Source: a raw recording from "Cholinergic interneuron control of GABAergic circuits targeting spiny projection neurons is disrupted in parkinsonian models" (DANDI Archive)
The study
The authors ask how striatal cholinergic interneurons control GABAergic circuits targeting spiny projection neurons, and whether this differs between healthy mice and Parkinson's disease models.

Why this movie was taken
It is one of many repeated trials measuring electrically evoked acetylcholine release in control and model mice, not chosen for what it shows. This is a Parkinson's model mouse (male C57BL/6; keywords mention dopamine depletion), mouse 1, slice 4, field 3, trial 2; the caption names no drug. A live 280 µm sagittal slice of striatum is imaged by two-photon at 920 nm. GRAB-ACh3.0 is a membrane sensor that brightens on binding extracellular acetylcholine. Left: fluorescence, fixed contrast. Right: dF/F against the 3 s before the pulse, black -20% to white +150%. The scanned disc is 50 µm across; black corners and central dot are unscanned. The 221 frames cover 0 to 11.3 s, about 0.05 s apart. One electrical pulse is logged at 4.95 s (near frame 97), from a bipolar electrode outside the field. Smoothing over 3 frames slightly blurs timing, and spatial smoothing, stronger on the right, blurs detail; fine flicker is photon noise. Motion and bleaching are uncorrected. No structures are labelled.

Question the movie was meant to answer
Does the acetylcholine sensor signal change around a single electrical pulse in this slice, and if so when, where, how much and for how long?

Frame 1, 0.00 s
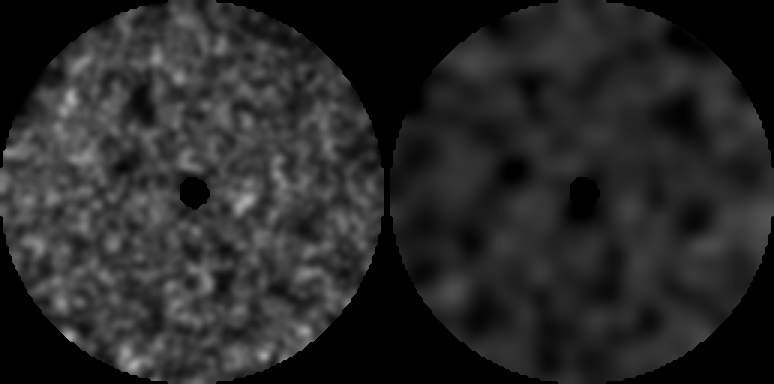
The tissue is striatal neuropil, where sparse cholinergic interneurons spread dense axons among the far more numerous GABAergic spiny projection neurons. In slices these interneurons usually fire on their own, releasing acetylcholine that acts on nicotinic and muscarinic receptors until acetylcholinesterase breaks it down, normally within milliseconds. Dopamine normally restrains them, partly through D2 receptors, so its loss in a Parkinson's model could alter both tonic and evoked release. The single pulse at 4.95 s should depolarise local axons, including cholinergic ones, and GRAB-ACh3.0 will report the acetylcholine that reaches sensor-bearing membranes. Because the sensor unbinds slowly compared with enzymatic clearance, its decay will outlast the transmitter itself.

At present the slice is unstimulated, and extracellular acetylcholine sits near its resting level: dF/F is close to zero across the disc, with only weak patchiness that photon noise could explain. Sensor fluorescence is spread as fine grain through the neuropil, as expected for membranes of many intermingled thin processes, and a few dim gaps are probably cell bodies or other profiles with little sensor. Resting fluorescence mixes unbound sensor with any bound by tonic acetylcholine, so this frame cannot say how much ambient transmitter is present.

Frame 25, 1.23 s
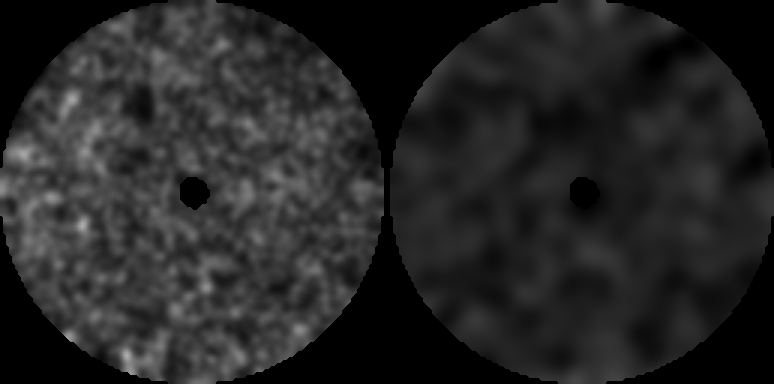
The unstimulated slice shows no discrete acetylcholine release over this first second or so. GRAB-ACh3.0 dF/F stays within a few percent of baseline across the disc, and its faint patches change place from one sample to the next, as photon noise would. Cholinergic interneurons may still be firing: asynchronous release from many overlapping axons, cut short by acetylcholinesterase, could average into a constant level, and small local transients could be lost in the noise. Silent axons would look the same.

The disc average slips from about 5% to 1-2% above the reference level over these 1.2 s. A loss this smooth and widespread at the start of scanning is probably mild bleaching, although a small fall in ambient acetylcholine would look the same. A slow decline must therefore be allowed for when any later level is read.

One dim gap and a few brighter spots in the neuropil keep their places, so they are real structure. The gap is only about 4 µm wide, too small for a whole spiny projection neuron soma; it is more likely a soma's edge, a thick dendrite or a small axon bundle, which refines my earlier cell-body guess.

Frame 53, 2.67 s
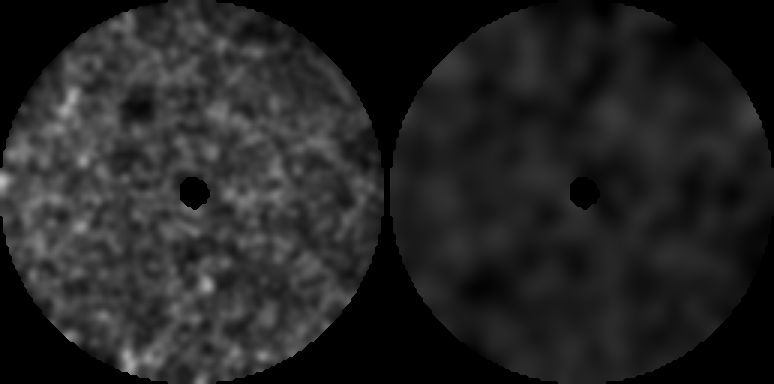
Acetylcholine in the unstimulated neuropil remains steady: GRAB-ACh3.0 dF/F stays near zero across the disc, and its weak patches change place between samples about a quarter of a second apart. This argues against a large spontaneous release event here. In other preparations the sensor takes hundreds of milliseconds or longer to relax, so a synchronous burst of the cholinergic axons should have left a rise lasting through more than one of these samples. Likewise, no sustained dip suggests a shared pause in their firing, although a dip would be hard to see if little sensor is bound at rest.

Tonic, unsynchronised firing balanced by acetylcholinesterase remains the likely state, but near-silent axons are not excluded. From about 1.95 s the recording is inside its own reference window, so a value near zero is partly built in. The small dim gap keeps its position, so the tissue is stable enough for evoked changes to be compared with this baseline.

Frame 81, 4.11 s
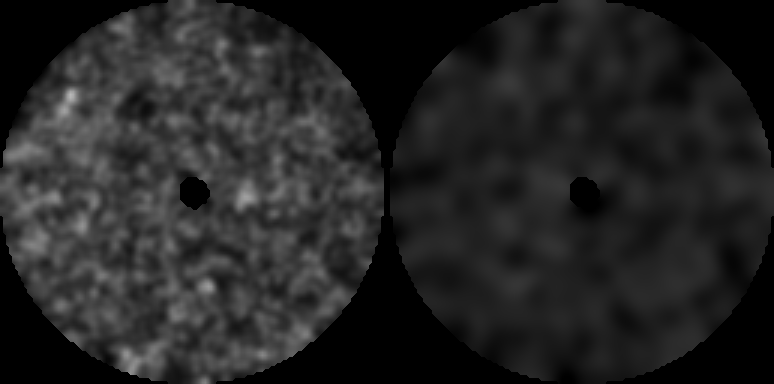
The striatal neuropil is still at rest, and its acetylcholine level did not visibly change between 2.67 and 4.11 s. GRAB-ACh3.0 dF/F stays near zero throughout the disc. A slightly brighter patch near the disc's edge at 3.85 s is gone by 4.11 s and is no stronger than the flicker elsewhere, so it does not count as local release.

With no pulse until 4.95 s, the cholinergic axons have now gone about four seconds without a detectable synchronous discharge in the sampled frames. Any ongoing firing is therefore probably scattered in time or too weak to register against the noise. That matters for the trial: terminals that had just released together could be partly depleted or held back by muscarinic autoreceptors, and nothing here suggests such a recent event. The small dim gap and the bright spots near it hold position, so the unstimulated slice is not drifting, although this cannot show whether the tissue will stay still when a pulse is delivered.

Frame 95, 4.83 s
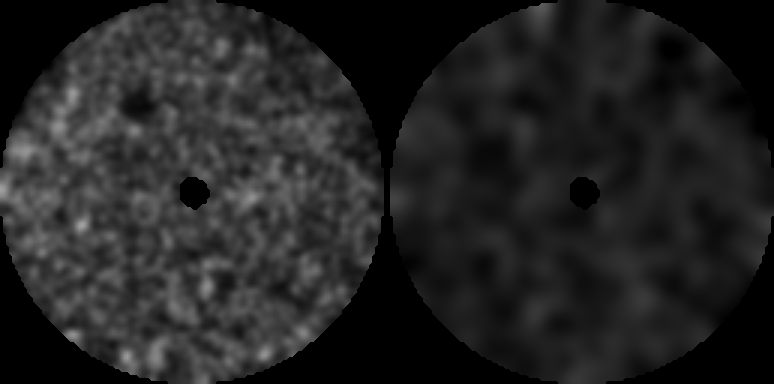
The neuropil stays at its resting acetylcholine level right up to the stimulus. From 4.11 to 4.83 s GRAB-ACh3.0 dF/F remains near zero across the disc, and its weak patches shift every tenth of a second or so. None persists or spreads, as acetylcholine release large enough to stand out from the noise should, given the sensor's slow unbinding. The cholinergic axons therefore show no detectable shared discharge just before the pulse, though scattered single-axon release could still be hidden.

This is the last view before the pulse at 4.95 s, about 0.12 s away, and the three-frame smoothing should not reach that far. A broad rise beginning within the next few frames could therefore be tied to the pulse rather than to an earlier spontaneous event. The dim gap and the brighter neuropil near it keep their places, which gives a fixed position against which any movement of the tissue at the pulse can be judged.

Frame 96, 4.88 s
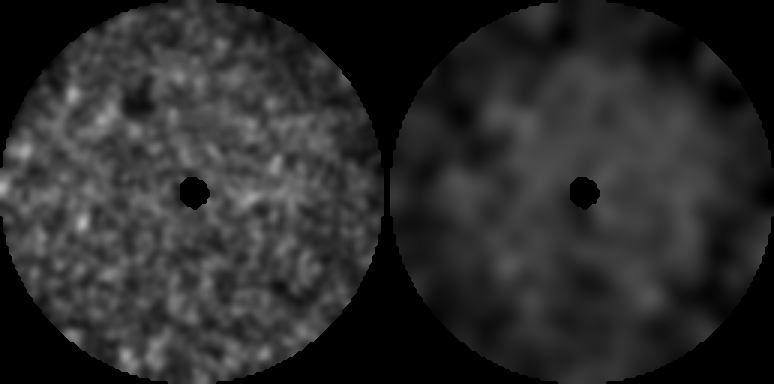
Acetylcholine appears to be starting to rise across the inner neuropil: GRAB-ACh3.0 dF/F climbs from near zero to roughly 15-20% over the central three quarters of the disc's radius, while the rim stays at rest. This is broader and more coherent than any earlier flicker. The dim gap shifts by only about 0.2 µm, far too little to brighten so much tissue, so more sensor is probably bound. Many cholinergic axons probably released together, driven by the pulse.

The label precedes the logged pulse by about 0.07 s, but a quarter of each smoothed frame comes from the next scan, which spans 4.95 s. A spontaneous discharge just before the pulse is less likely but not excluded.

The centre-first pattern need not mean that acetylcholine spreads outward. The disc and its unscanned centre suggest a spiral scan; if it runs inward at an even pace, the responding area ends about where the beam would have been at 4.95 s, so the rim was sampled before the pulse and the centre after it. A rim that soon catches up would fit this.

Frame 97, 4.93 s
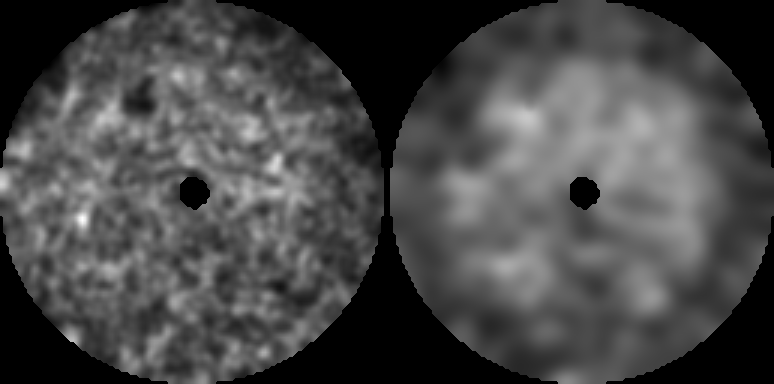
The cholinergic axons have released acetylcholine across the neuropil. In one frame GRAB-ACh3.0 dF/F in the inner disc climbs from about 20% to roughly 55-65%, with patches near 100%. The rim reaches about 25%, close to where the centre was a frame earlier. This one-frame lag supports the inward-scan explanation and argues against acetylcholine spreading outward from the middle.

The centre roughly triples. Because the smoothing gives a post-pulse scan a quarter of the weight in the last frame and three quarters, with its neighbour, in this one, an abrupt rise that then held steady would also triple. Sensor binding may therefore have been nearly complete within a frame of the pulse, and no slow build-up of acetylcholine is needed.

The rise is broad but uneven, with a strong patch beside the dim gap. The gap and its neighbours have shifted together by about 0.5 µm, so the slice itself moved at the pulse. Neuropil carried over the edge of the sensor-poor gap would look like a strong local response, so the patch is poor evidence for densely packed release sites.

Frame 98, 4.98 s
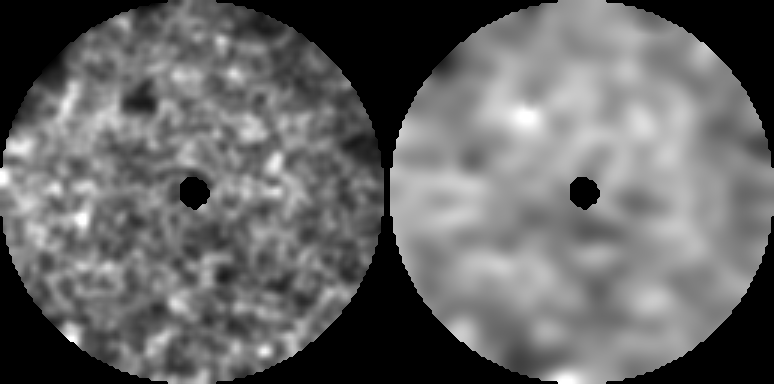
Evoked acetylcholine has now reached sensor-bearing membranes across the whole disc. The rim jumps from about 25% to roughly 70-75% dF/F and nearly catches up with the centre, so the earlier centre-first pattern came mainly from scan timing, and the pulse probably recruited overlapping cholinergic axons throughout this 50 µm patch. The inner neuropil gains less, reaching about 80-90%. Sensor binding there is therefore probably nearing its peak, as expected if release was brief and acetylcholinesterase is already removing free transmitter, though a three-frame average cannot time the peak exactly.

The response stays uneven. Its strongest patch, at the top of the scale (about 150%), lies just inside one edge of the dim gap's resting outline. The gap and the surrounding neuropil have now moved together by about 0.65 µm, which carries sensor-rich neuropil over that edge and inflates dF/F there. When the shift is allowed for, the patch falls to about 120%, so most of its excess is movement rather than a release hotspot. So small a sideways shift cannot roughly double the fluorescence of the whole disc, and the widespread rise is still best explained by acetylcholine.

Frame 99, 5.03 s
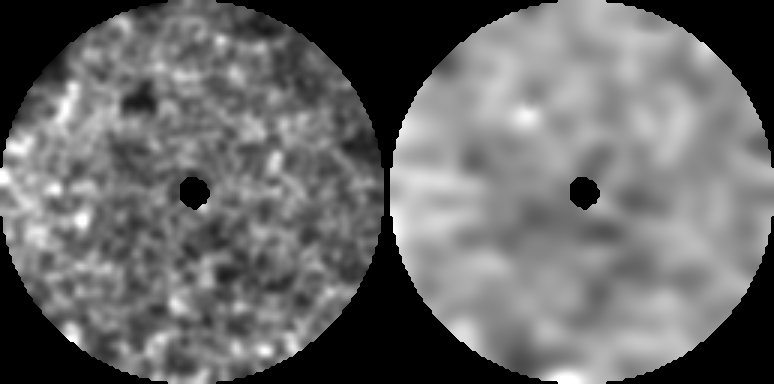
Sensor-bound acetylcholine has probably passed its peak in the inner neuropil, about 0.1 s after the pulse. GRAB-ACh3.0 dF/F there slips from about 80-90% to roughly 70-75%, most clearly around the centre, while much of the rim rises to about 85-95%. This opposite change fits the same one-frame scan lag, with the rim now near the stage the centre reached at 4.98 s, rather than acetylcholine moving outward.

An early downturn suggests that release was brief, and that acetylcholinesterase and diffusion removed free transmitter faster than the cholinergic axons supplied more. The fall probably follows sensor unbinding in part, so the transmitter itself may have cleared sooner.

The strong patch beside the dim gap persists but weakens slightly, and the tissue is still displaced by about 0.6 µm, so movement continues to exaggerate it. One side of the rim responds most, above 100% in places; its resting fluorescence is not low and its lead survives when the shift is allowed for, so locally stronger release is possible, though edge noise could contribute. A small change of focus along with the sideways shift cannot be excluded.

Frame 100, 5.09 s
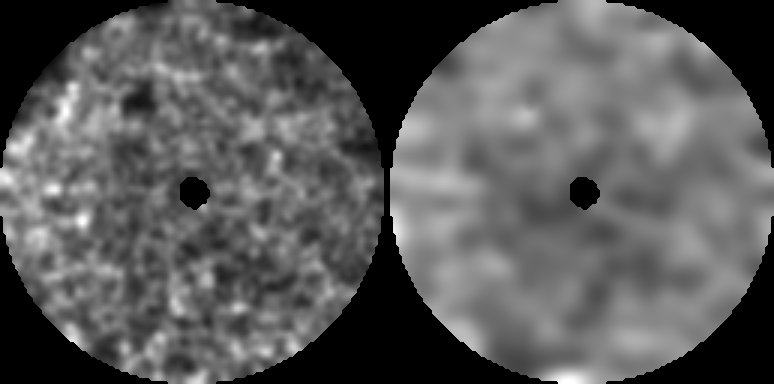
Sensor-bound acetylcholine is now falling across most of the neuropil. GRAB-ACh3.0 dF/F around the centre drops from about 70-75% to roughly 50-55%, and much of the rim, which was holding or rising a frame earlier, now declines too. The rim turning one frame after the centre again fits scan timing, and supports the earlier reading of a peak near 5.0 s.

Losing about a fifth of the signal in 0.05 s, if sustained, would mean a decay over about 0.2 s. Acetylcholinesterase can act much faster close to a release site, so sensor unbinding probably contributes to this pace. It need not be the only limit: in other mouse striatal slices, inhibiting the enzyme lengthened the decay of this sensor's evoked signal [PMC13449880]. Weak continuing release could slow the fall further, but nothing suggests a second synchronous discharge of the cholinergic axons.

The patch beside the dim gap falls from near 150% to about 100%. The tissue is still displaced by more than 0.5 µm, so this patch mixes the fading response with neuropil carried over the gap's edge and does not mark a lasting release site. An inner patch on the disc's other side stays near 90-100%, as does part of the strongest rim, so the decline is uneven.

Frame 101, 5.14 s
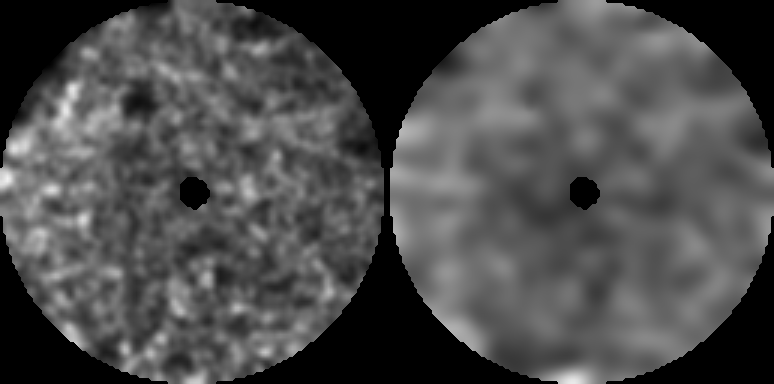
The neuropil keeps losing sensor-bound acetylcholine, and nothing suggests that the cholinergic axons have discharged together again. GRAB-ACh3.0 dF/F around the centre falls from about 50% to roughly 35-40%, and most of the surrounding tissue falls to about 45-55%. Losing about a quarter of the signal per frame for two frames points to a time constant near 0.2 s, a pace that sensor unbinding and removal of free transmitter could both shape.

The inner patch that stood near 90-100% drops to about 70%, roughly in step with its surroundings, so it shows no sign of prolonged local release. The strongly responding side of the rim averages about 60%, above the roughly 42% of the weakest sectors opposite, a difference that inward scan timing alone cannot explain and that remains when the tissue shift is allowed for. Denser cholinergic terminals are one possibility. Because this side is also brighter at rest, more sensor relative to background fluorescence could equally raise its dF/F.

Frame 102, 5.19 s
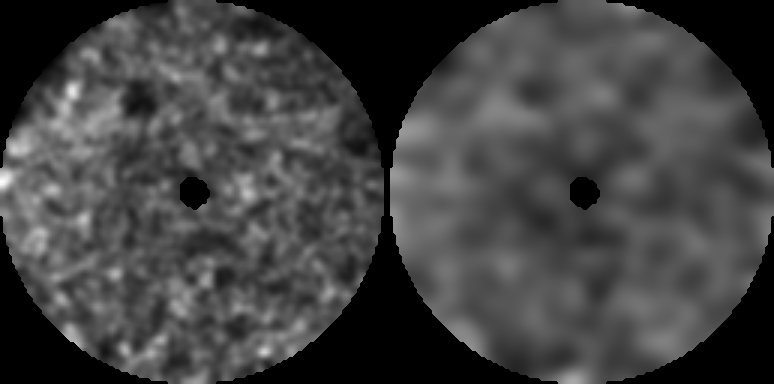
The neuropil is still shedding sensor-bound acetylcholine, with no sign of renewed release about 0.24 s after the pulse. GRAB-ACh3.0 dF/F falls from about 35-40% to roughly 25-30% around the centre and from about 45-55% to about 35-45% across much of the surrounding tissue. This third consecutive loss of about a quarter or slightly less keeps the time constant near 0.2 s. Because the decline shows no plateau yet, any continuing release from the cholinergic axons is probably small compared with the initial burst, although slow unbinding could mask a weak tail.

The strongly responding side also falls, to about 45-50%, while staying above most of the tissue. Its similar pace suggests a larger initial response or better sensor contrast there, rather than slower acetylcholine clearance. One edge of the dim gap and a dim profile at the opposite rim are now among the lowest in dF/F. At the gap this fits the tissue's remaining shift of about 0.5 µm, which moves sensor-poor structure over neuropil that was brighter at rest; it is not a sign of less acetylcholine.

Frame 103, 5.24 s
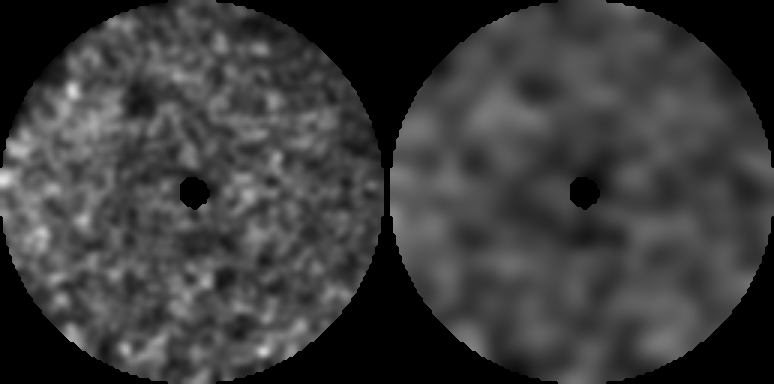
Sensor-bound acetylcholine keeps falling throughout the neuropil, now to about a third of its peak some 0.3 s after the pulse. GRAB-ACh3.0 dF/F slips to roughly 15-25% around the centre and about 30% across much of the surrounding tissue. This loss of about a fifth fits the same roughly 0.2 s decay, given the noise. Any cholinergic release still under way is therefore too weak to halt the decline. The sensor has not yet returned to rest, but this residual binding need not mean that much free acetylcholine remains.

The strongly responding side falls to about 35%, keeping its lead in proportion, so slower local clearance still seems unlikely. One edge of the dim gap stays low in dF/F, as the tissue's persisting shift of about 0.5 µm would produce, but the dim profile at the opposite rim no longer stands out, so its low value at 5.19 s was probably noise. A new near-zero spot beside the unscanned centre is too small and isolated to suggest faster clearance.

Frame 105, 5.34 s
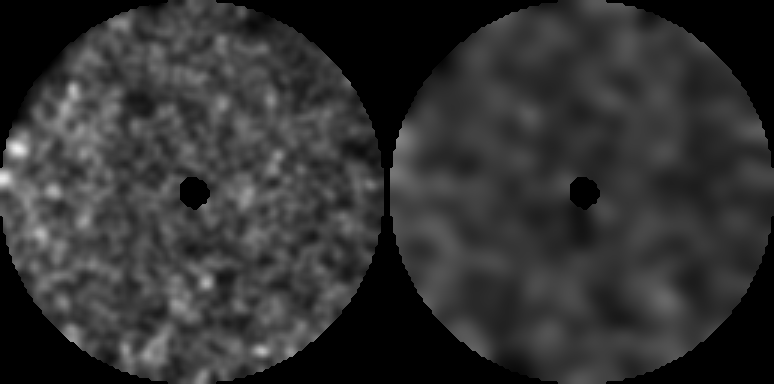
Sensor-bound acetylcholine is now approaching its resting level, about 0.4 s after the pulse. GRAB-ACh3.0 dF/F drops to roughly 15-20% across much of the neuropil and about 10-15% around the centre, from about 30% and 15-25% at 5.24 s. Losing about 40% in 0.1 s still fits a time constant near 0.2 s, so any later release from the cholinergic axons remains too weak to create a clear plateau.

The strongly responding side has fallen to about 20-30%, nearly merging with its surroundings, which again argues against slower clearance there. One small rim spot stays near 40-45%, but edge noise could explain it.

The dim gap no longer stands out in dF/F, although the tissue is still displaced by roughly 0.4-0.5 µm and is easing back more slowly than the acetylcholine signal fades. Cholinergic interneurons may pause after synchronous activation, but no broad dip below baseline shows yet, and residual sensor binding could hide one.

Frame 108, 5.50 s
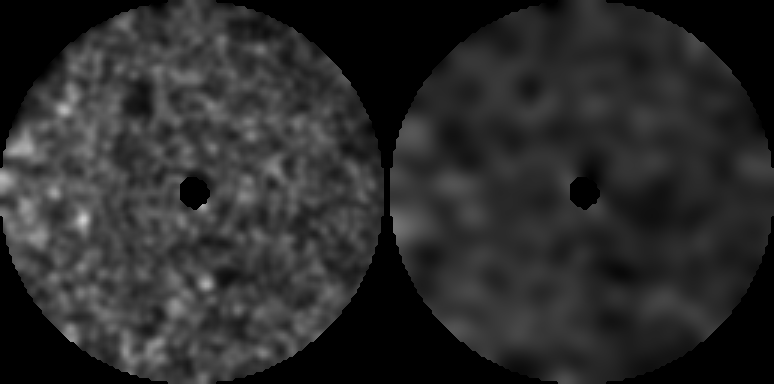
Most of the neuropil's sensor is now close to its resting state, about 0.55 s after the pulse. GRAB-ACh3.0 dF/F slips from roughly 15-20% at 5.34 s to about 5-10% across much of the disc, without a rebound. Roughly halving in 0.16 s still fits the decay near 0.2 s, so the cholinergic axons show no second shared discharge, and most evoked acetylcholine has probably long been hydrolysed.

The strongly responding side keeps a few patches near 20-25%, so calling it nearly merged at 5.34 s was premature. These patches shift between frames, and a larger initial response or noise explains them as well as slower local clearance.

Small spots near or below zero, including one beside the unscanned centre, are too isolated to indicate a cholinergic pause. A pause could still exist: the residual signal keeps the average just above baseline, and a loss of tonic acetylcholine might barely change the sensor.

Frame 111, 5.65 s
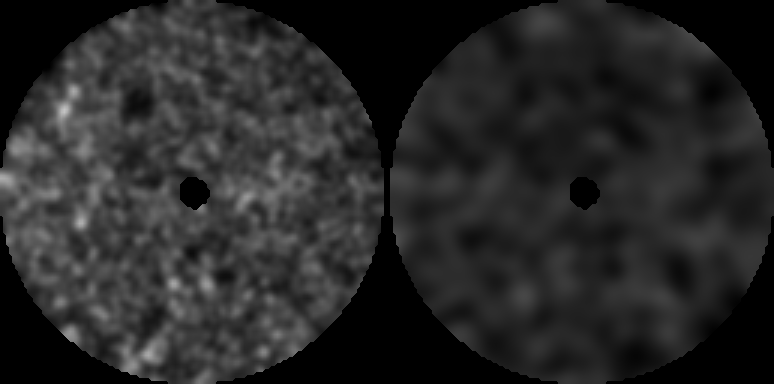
The neuropil has nearly finished its return to rest, about 0.7 s after the pulse. GRAB-ACh3.0 dF/F slips from about 5-10% to about 4% above baseline across most of the disc. The remaining change is about as small as the flicker, so these frames cannot refine the earlier decay estimate of about 0.2 s, nor say whether the last few percent are the end of that decay or a weak, slower tail.

The tissue is still displaced by almost 0.4 µm, more than half of its greatest shift, while about 95% of the sensor signal has gone. The evoked signal is therefore not simply a product of movement.

The strongly responding side has now lost most of its lead. Two rim patches there hold through 5.55 s, weaken at 5.60 s and blend in by 5.65 s. My remark that its patches shift was too broad, although frame averaging also makes noise linger. Any local slowing of clearance was therefore slight and brief.

Small spots below baseline remain scattered and change place, so they do not show a shared cholinergic pause. With residual binding now small, a broad, sustained dip in later frames would be more telling.

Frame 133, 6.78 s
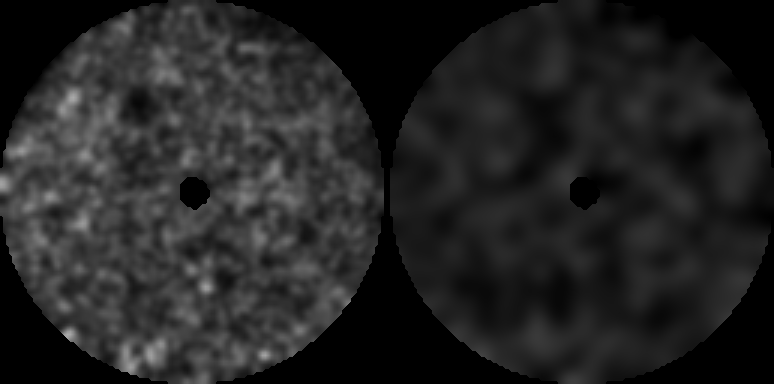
The neuropil completes its return to rest, and the cholinergic axons show no second shared discharge between about 0.7 and 1.8 s after the pulse. The return is not one smooth decay: GRAB-ACh3.0 dF/F holds at about 2-4% above baseline until roughly 6.3 s and reaches about 1% below it by 6.7 s. Weak continuing release or slowly unbinding sensor could make such a tail. So could the tissue, which eases back from almost 0.4 µm of displacement to about 0.1 µm over the same interval and may be changing focus slightly, so the tail is weak evidence for prolonged release.

The level about 1% below baseline at the end continues the slow decline seen before the pulse and needs no cholinergic pause to explain it. The darkest area, a rim sector at 6.78 s, has weak resting fluorescence, so its low value is not good evidence for a local loss of acetylcholine.

A small patch beside the dim gap brightens at 6.22 s, is weaker at 6.42 s and is gone by 6.57 s. Low resting fluorescence and the tissue's remaining shift can both inflate dF/F at the gap's edge, so this is not convincing spontaneous release.

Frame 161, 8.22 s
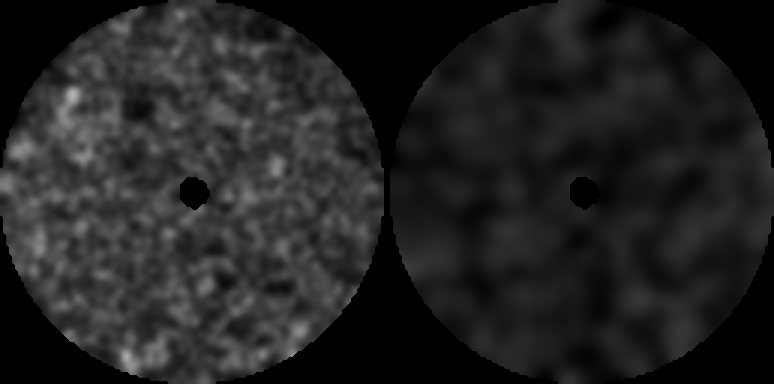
The neuropil stays at rest from about 1.8 to 3.3 s after the pulse, and acetylcholine shows no late rise. GRAB-ACh3.0 dF/F averages about 1% below zero at first and about 3% below by 8.22 s. A faint spot near the centre at 7.76 s has blended in by 7.96 s, so it is no stronger evidence of release than the other flicker. The single pulse therefore set off no detectable delayed or repeated shared discharge of the cholinergic axons.

The offset below baseline deepens slowly instead of recovering. Cholinergic pauses described in other work usually last a few hundred milliseconds, whereas this decline is gradual, covers the whole disc and continues one already under way before the pulse. Mild bleaching is its likeliest cause, although a lasting fall in tonic release is not excluded. The rim sector that was darkest at 6.78 s does not stay consistently low, which supports noise there. The dim gap is back within about 0.1 µm of its resting place, so nearly the same tissue is being sampled again.

